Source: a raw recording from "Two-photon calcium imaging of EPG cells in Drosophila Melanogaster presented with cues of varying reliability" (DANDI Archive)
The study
The authors image EPG neurons, the head-direction (compass) cells of the Drosophila central complex, while flies get visual and/or wind direction cues of varying reliability. They ask how cue reliability shapes the head-direction signal, and how cues are combined and learned.

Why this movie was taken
It is one of many recordings, not chosen for what it shows. A head-fixed adult female (fly 68, 60D05/GCaMP7f) walks freely on an air-supported ball while a bright stripe rotates around it in open loop, independent of its turns. Stripe speed, direction and position are not in the file. EPG axons tile the protocerebral bridge, which runs across the frame; each half maps the full circle of directions. GCaMP7f brightens with calcium, a proxy for activity. Top: fluorescence. Bottom: rise above each pixel's 20th percentile in this clip; leftover brain movement also shows there. 138 frames, 0 to 29.88 s, about 0.22 s apart, each averaging 2 volumes and 12 planes, so depth is lost. In-plane motion corrected, smoothed, fixed contrast; rotated 90 degrees, possibly mirrored; scale not recorded. Ball heading, sampled each second from 0 to 27 s, stays between -23 and 27 degrees, nearly constant from about 5 to 16 s.

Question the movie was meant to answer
How is EPG activity distributed along the two halves of the bridge, and does it change over time while the stripe rotates independently of the fly's turns?

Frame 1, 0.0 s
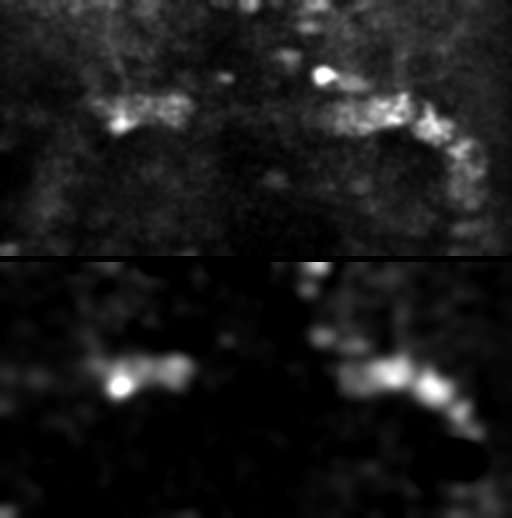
EPG neurons are the fly's compass cells. From other work, each has dendrites in one wedge of the ellipsoid body and sends an axon to one glomerulus of the protocerebral bridge. Recurrent excitation and broad inhibition normally confine activity to one bump in the ring, which appears as a matched bump in each half of the bridge. Self-motion signals, through PEN neurons, shift the bump as the fly turns, while visual ring neurons, through plastic inhibitory synapses, tie it to landmarks. Here the stripe rotates regardless of the fly's turns, so the two inputs conflict: a bump following vision should travel along the bridge, and one following self-motion should move little while ball heading is steady.

At the start, EPG activity is already localised in both halves. In the more completely visible half, calcium peaks in two neighbouring mid-bridge patches and falls off to both sides; the farthest lateral axons have resting fluorescence but little rise above baseline. In the other half, the rise is strongest in a compact lateral spot, with a weaker medial patch. This is consistent with paired bumps, although one frame cannot show whether they are phase-matched. The compact spots outside the bridge are probably somata or neurites, so I leave them out of the compass readout.

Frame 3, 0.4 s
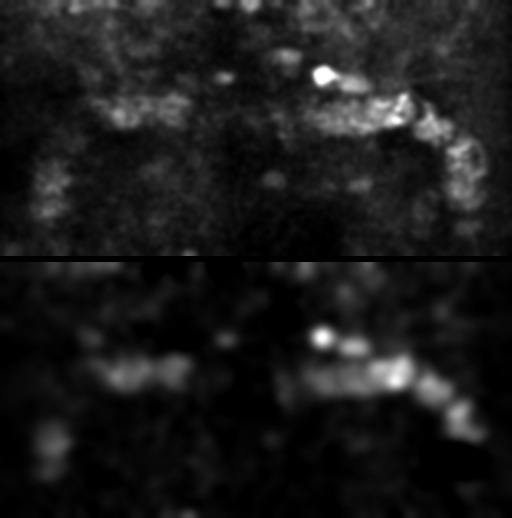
The compass bump stays roughly in place over this first 0.4 s, with no clear travel along the bridge. In the more complete half, calcium still peaks in the more medial of the two mid-bridge patches, while its lateral neighbour dims and weak signal appears both toward the midline and further laterally. EPG neurons driven by a moving bump should gain activity on one side as they lose it on the other, and that is not what happens here.

Most of the change comes in the first 0.2 s, when the other half loses its compact bright spot, its lateral arm appears, and spots outside the bridge change too. Such simultaneous changes probably reflect brain movement in depth, which in-plane correction cannot remove, although a calcium contribution is possible. I would therefore no longer treat that spot as the bump's peak: this half now shows two modest, similar patches, dimming slightly by 0.4 s, so phase matching remains unresolved.

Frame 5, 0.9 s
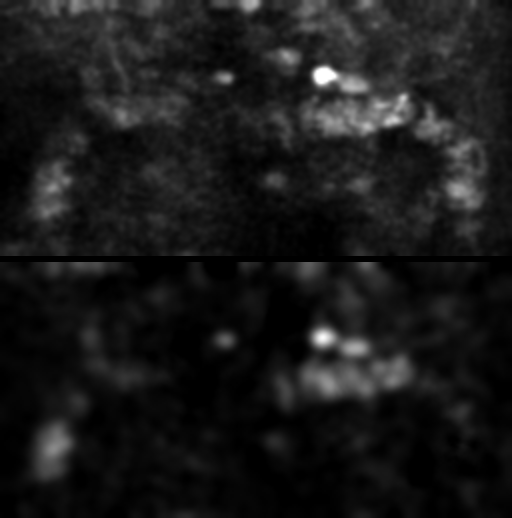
The compass bump is now travelling along the bridge. In the more complete half, EPG calcium falls first in the lateral glomeruli, then in the patch that peaked at 0.4 s, while axons nearer the midline brighten slightly and hold the strongest bridge signal by 0.9 s. In the other half, the mid-bridge axons fade as the lateral arm brightens. Loss on one side with gain on the other is what a shifting bump should produce. Both halves also shift the same way along the bridge, toward the midline in one and away from it in the other, as expected for linked copies of one ring bump. The spots outside the bridge barely change, so brain movement is a poor explanation; the lateral arm's earlier appearance, which I attributed to movement, may have been partly real.

The rotating stripe could be driving this through visual ring neurons, but stripe position is unknown and a turn by the fly is not excluded. GCaMP decay probably broadens the bump's trailing side.

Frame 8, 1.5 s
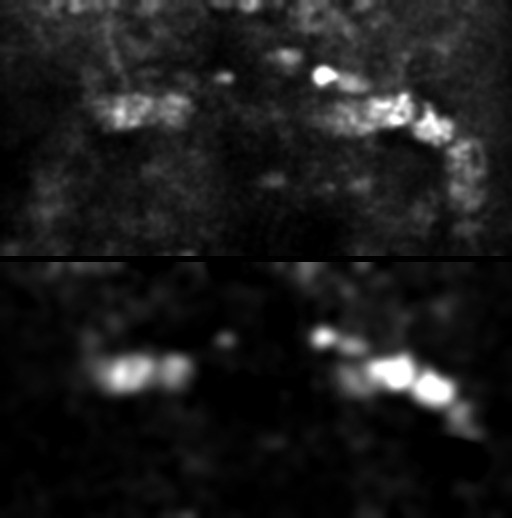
The compass bump reverses direction and strengthens. After a pause to about 1.1 s, EPG axons nearest the midline in the more complete half lose calcium while mid-bridge axons, then their lateral neighbours, brighten strongly. In the other half, the lateral arm fades as two mid-bridge patches light up. Both halves thus shift together along the bridge, opposite to the earlier drift. Such paired gain and loss supports linked copies of one bump; the little-changed spots outside the bridge make brain movement a weak explanation.

Most of the shift occurs between 1.1 and 1.3 s, with further lateral recruitment by 1.5 s. Recurrent excitation probably builds the new peak while inhibition silences the trailing axons. The rise suggests stronger drive, perhaps visual or from the fly's movement; clipped brightness hides the peak's true height.

The reversal does not fit steady tracking of a stripe turning one way at constant speed. A stripe reversal, a brief turn by the fly or instability of a weak bump all remain possible.

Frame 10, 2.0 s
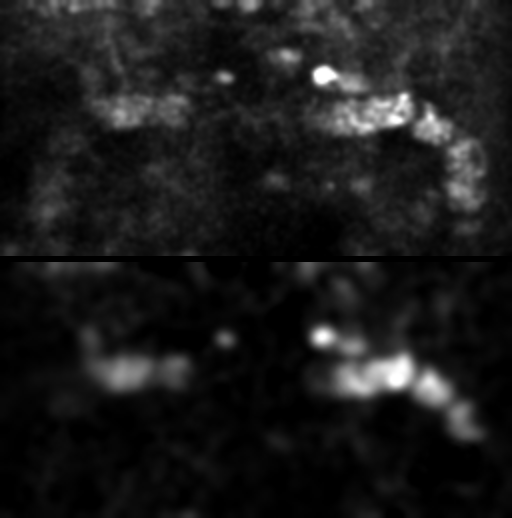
The compass bump weakens, spreads and begins to drift back the way it went around 0.9 s. In the more complete half, EPG axons lateral to the peak lose calcium steadily, while those just medial to it brighten by 1.7 s and stay bright as the peak itself dims. In the other half, both mid-bridge patches fade and the lateral arm recovers slightly. The shift is therefore again toward the midline in one half and away from it in the other, as linked copies should move, though the second half shows mostly fading. The spots outside the bridge hold nearly steady, arguing against brain movement.

The far-lateral axons also gain a little calcium by 1.7 s, so this is partly broadening rather than clean travel. Drive to the ring has probably weakened, with GCaMP decay slowing the visible loss. The surge at 1.5 s now looks like a brief excursion, perhaps reflecting a small turn or conflicting visual and self-motion input; these frames cannot separate them.

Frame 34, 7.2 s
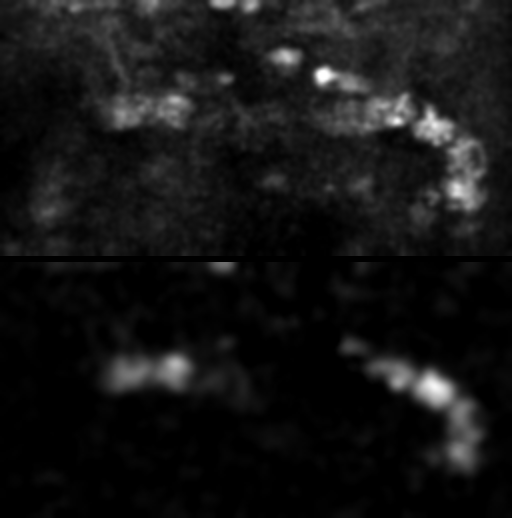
The compass bump completes one clear circuit, then travels less cleanly. It first drops back toward the midline at 2.2 s. From 2.4 to 3.7 s EPG activity moves laterally in the more complete half, while the other half's lateral arm hands activity to its mid-bridge axons. By 4.1 s the lateral end has faded and the midline axons and the other half's lateral arm are bright. Because the ends of each half represent neighbouring directions, this is wrap-around.

The next lap is less orderly. At 4.6–5.0 s the far-lateral axons and the other half's midline-side axons brighten before the earlier peak has faded, so activity is briefly split. Paired mid-bridge bumps then dominate at 5.2–5.5 s, move on and wrap by 6.1 s. Signal is weak and spread at 6.5–6.8 s, and the mid-bridge bumps rebuild by 7.2 s, about a third weaker than at 5.5 s in the more complete half, without clear passage through the axons between. A backward return, a jump or regrowth in place all remain possible.

The ball turns about 30 degrees between 4 and 5 s, which could have disturbed the bump, but heading is then nearly constant. Self-motion is therefore an unlikely driver of the later movement; visual ring neurons following the stripe probably pull the bump, though stripe position is unknown.

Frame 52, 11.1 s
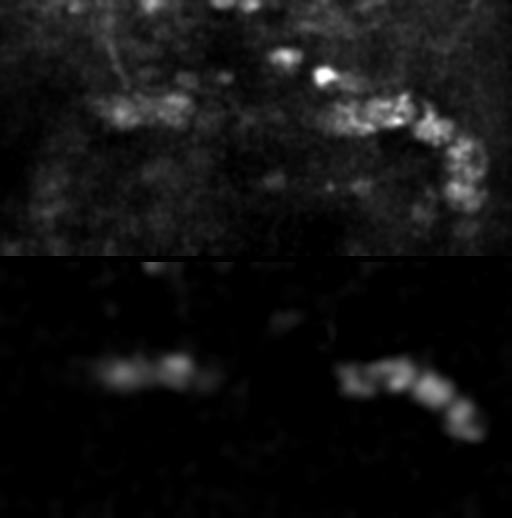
The compass bump makes one incomplete lap by a jump, then travels round more cleanly. After 7.2 s it wraps, so that by 7.9 s the midline axons and the other half's lateral arm are bright, and it creeps laterally from the midline until 8.5 s. The far-lateral end of the more complete half stays lit alongside. Between 8.7 and 9.2 s both sites fade and paired mid-bridge bumps appear, but the axons between midline and mid-bridge never brighten clearly. Activity has therefore jumped or been handed over, probably as competing sites in the ring inhibit one another, rather than travelled through them.

The next lap is more continuous. Activity shifts laterally by 9.4 s, weakens across the bridge at 9.6 s, then lights the midline axons and the other half's lateral arm by 9.8 s. It steps laterally to 10.3–10.5 s, and mid-bridge bumps re-form by 10.7 s. Far-lateral axons brighten again at 10.5 s, so GCaMP decay alone cannot explain them and a split bump is possible. By 11.1 s the bump is dimmer and broader than at 7.2 s.

Mid-bridge peaks near 7.2, 9.2 and 10.9 s keep almost the same interval whichever route the bump takes. That suggests a periodic input sets the beat. With ball heading steady, the stripe acting through visual ring neurons is the likely source, though one-second heading samples could miss brief turns.

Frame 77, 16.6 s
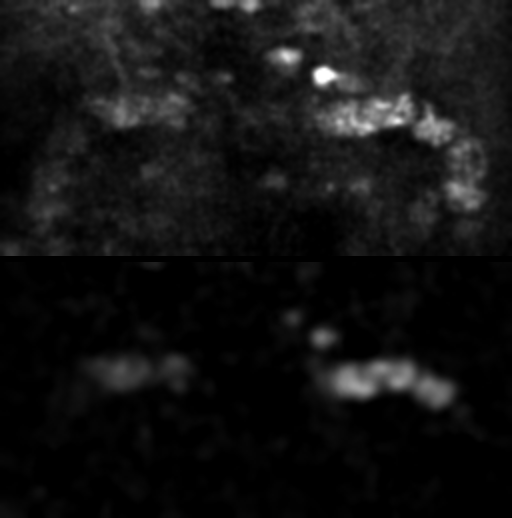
The compass network circles in one direction at a steady pace, while its activity sinks to a minimum and begins to recover. Paired mid-bridge bumps peak near 13.0 and 14.9 s and are building again at 16.6 s, so each turn takes just under 2 s. The peak at 13.0 s rises only about two thirds as far above baseline as the one near 10.9 s in the more complete half; the 15.0 s pattern nearly matches 11.1 s, and 16.6 s resembles 14.6 s but is brighter.

Within these circuits, EPG activity steps laterally from the midline of the more complete half while the other half's lateral arm hands activity to mid-bridge axons. The sequence is clear from 12.0 to 13.3 s and again from 15.7 to 16.6 s, which supports phase-linked copies of one bump.

Ball heading is nearly constant for most of this time, so such regular travel is best explained by visual ring neurons following the stripe, though its position remains unknown. The weak activity with intact timing suggests that bump gain and bump movement are controlled separately; the fly's quiet state may lower the gain. A faint far-lateral signal flickers through 15.7–16.4 s while the main bump is near the midline; coupling across the bridge's ends might sustain it, but GCaMP decay probably contributes.

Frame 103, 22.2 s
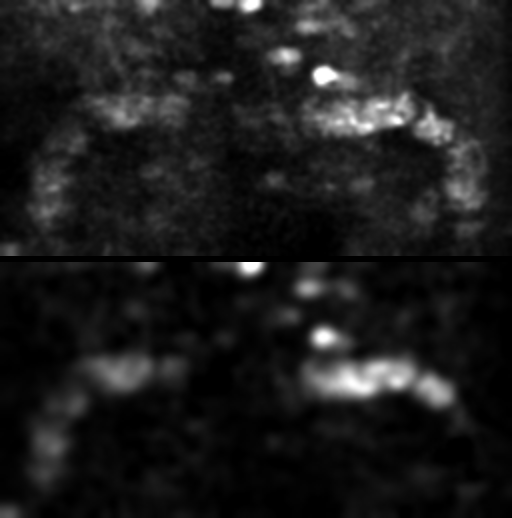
The compass network keeps circling in the same direction at just under 2 s per turn, and EPG activity in the bridge strengthens abruptly. The mid-bridge peak near 17.0 s rises about two thirds further above baseline than the one two seconds earlier, and later laps stay strong. The ball starts to make small turns again by 17 s. In other work the EPG bump grows with turning speed (PMC12724720), so renewed movement or arousal probably raises the gain. Spots outside the bridge brighten more gradually, so a depth shift may contribute but is unlikely to be the whole cause. The ball never turns a full circle, so visual ring neurons following the stripe remain the likely driver of the circling.

The last wrap-around is clean: activity fills the lateral end of the more complete half by 20.9 s, then occupies its midline axons and the other half's lateral arm at 21.4 s, without the far-lateral flicker seen earlier. From there the bump moves steadily rather than pausing. Between 21.4 and 22.2 s its peak passes laterally from the midline axons toward mid-bridge, while in the other half it moves from the lateral arm through the elbow into mid-bridge axons. This orderly hand-over in both halves is what linked copies of one travelling bump should show.

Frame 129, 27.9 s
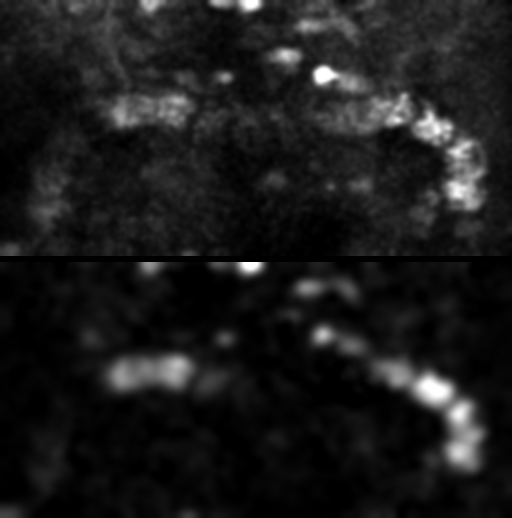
The compass network keeps its beat through two more turns, then the bump backs up. Activity wraps by 23.1 s after a weak, spread-out state at 22.9 s, and the mid-bridge bumps that follow last longer than usual, from about 24.0 to 24.6 s. The ball turns by about 29 degrees between 24 and 25 s, so the fly's own turning could contribute here. EPG activity at 26.0 s resembles that at 22.2 s in a dimmer form, consistent with two turns of about 1.9 s. The bump then strengthens and shifts laterally in the more complete half and toward the midline in the other, and by 27.0 s it has wrapped to the first half's midline axons and the second half's lateral arm, where it lingers until 27.5 s.

The next step is different. Far-lateral EPG axons in the more complete half brighten through 27.7 s while the rest of the bridge is weak, then activity spreads medially by 27.9 s as the other half's midline-side patches light up. The axons lateral to the midline, which carried the bump on earlier laps, stay weak. This indicates backward travel across the seam, or a hand-over between two competing peaks, more than another forward lap; a fast forward jump is possible. The far-lateral signal is then part of the bump's return. Visual drive remains likely, but it no longer carries the bump all the way round.

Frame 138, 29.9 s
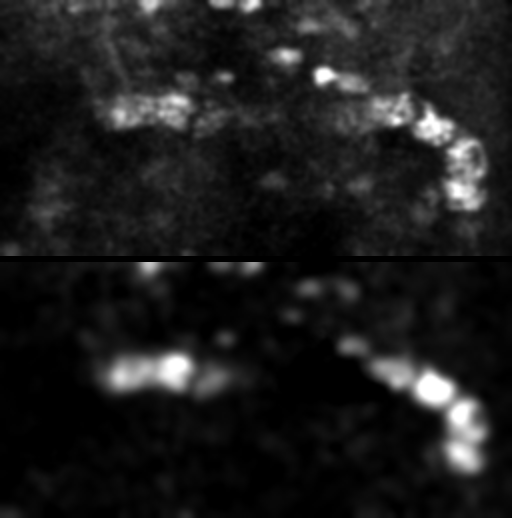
The compass bump now swings out to the bridge's ends and back instead of going round. At 28.4 s EPG activity is mid-bridge in both halves. It then drains laterally in the more complete half and toward the midline in the other, so that by 28.8–29.2 s calcium sits at the seam: the far-lateral end and midline axons of the first half, and the other half's lateral arm. By 29.7 s the far-lateral end leads while the mid-bridge bumps rebuild. By 29.9 s the first half gains medially and the other laterally, a matched backward shift that favours linked copies of one bump over regrowth in place. Axons between the midline and mid-bridge of the more complete half, which a forward lap would have crossed, stay almost silent throughout; an unsampled jump remains possible.

The bump has changed from one-way laps to a swing, yet mid-bridge activity still returns after a little under 2 s. This suggests that a periodic input sets the beat and the ring only sometimes follows it the whole way. Visual ring neurons could impose the backward shift if the stripe itself reverses, or the bump could slip back when visual pull weakens over part of the circle. Ball heading is unsampled after 27 s, so a turn by the fly is also possible.

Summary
EPG compass neurons hold heading as an activity bump, shaped by recurrent excitation and broad inhibition and copied into both halves of the bridge. Visual ring neurons and self-motion inputs can each move it. Here the bump never settles. Mid-bridge EPG axons in the more complete half pulse with calcium about 17 times in 30 s, every 1.9 s, and are nearly silent between most pulses. Spots outside the bridge show little of this rhythm, so brain movement is not its cause.

The beat stays the same while the route changes. Before 2.4 s the bump swings back and forth over a short arc. It circles once by about 4 s, then splits or jumps in some laps up to 9.2 s. From about 9 to 27 s it makes about nine laps in one direction: laterally in the more complete half, and from the lateral arm toward the midline in the other. After 27.5 s it swings back across the seam between the bridge's ends. Pulses dim from about 7 s, are weakest near 13 s and recover at 17 s.

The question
EPG activity is concentrated in one broad region of each half, and the two regions usually shift the same way along the bridge, as linked copies should. They change clearly and rhythmically. The strongest evidence is from 5 to 16 s: pulses continue near 5.4, 7.2, 9.2, 10.9, 13.0 and 14.9 s while ball heading barely changes. Self-motion is therefore an unlikely driver and visual drive from the stripe is probable. Another rotating-stripe recording of this fly has the same beat, and one from another fly has a beat near 3.8 s, as expected if the stimulus sets it. If each lap matches one stripe rotation, the stripe turns at about 190 degrees per second, but without stripe position, tracking and lag cannot be tested. The second half is dimmer and incomplete, so exact phase matching remains unmeasured.

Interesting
1. Bump strength falls after the fly stops turning and recovers as turning resumes, while the rhythm holds. At 13 s the mid-bridge rise is just over a third of its early peak. Two other flies in this dataset also dim when heading is steady, and EPG bumps grow with turning speed in other work (PMC12724720). I am fairly confident that gain follows behaviour, less so of the mechanism. Compare amplitude with forward and turning speed, using a calcium-independent marker.

2. The bump can circle, swing or jump at one beat. Visual drive may be too weak over part of the circle to carry it round, leaving it to slip back or hand over to a second peak (4.8, 8.5–9.2, 27.7 s). Confidence is moderate for the change of route and low for the cause. Fit one- and two-bump models against stripe position.

3. Mid-bridge activity lasts longer in some cycles (near 5.4 and 24.4 s), though average timing stays regular. The ball turned by about 30 degrees within the second before or around each, so a turn may briefly oppose visual drive. Confidence is low, with two cases. Sample heading at the imaging rate and test whether turns predict dwell.

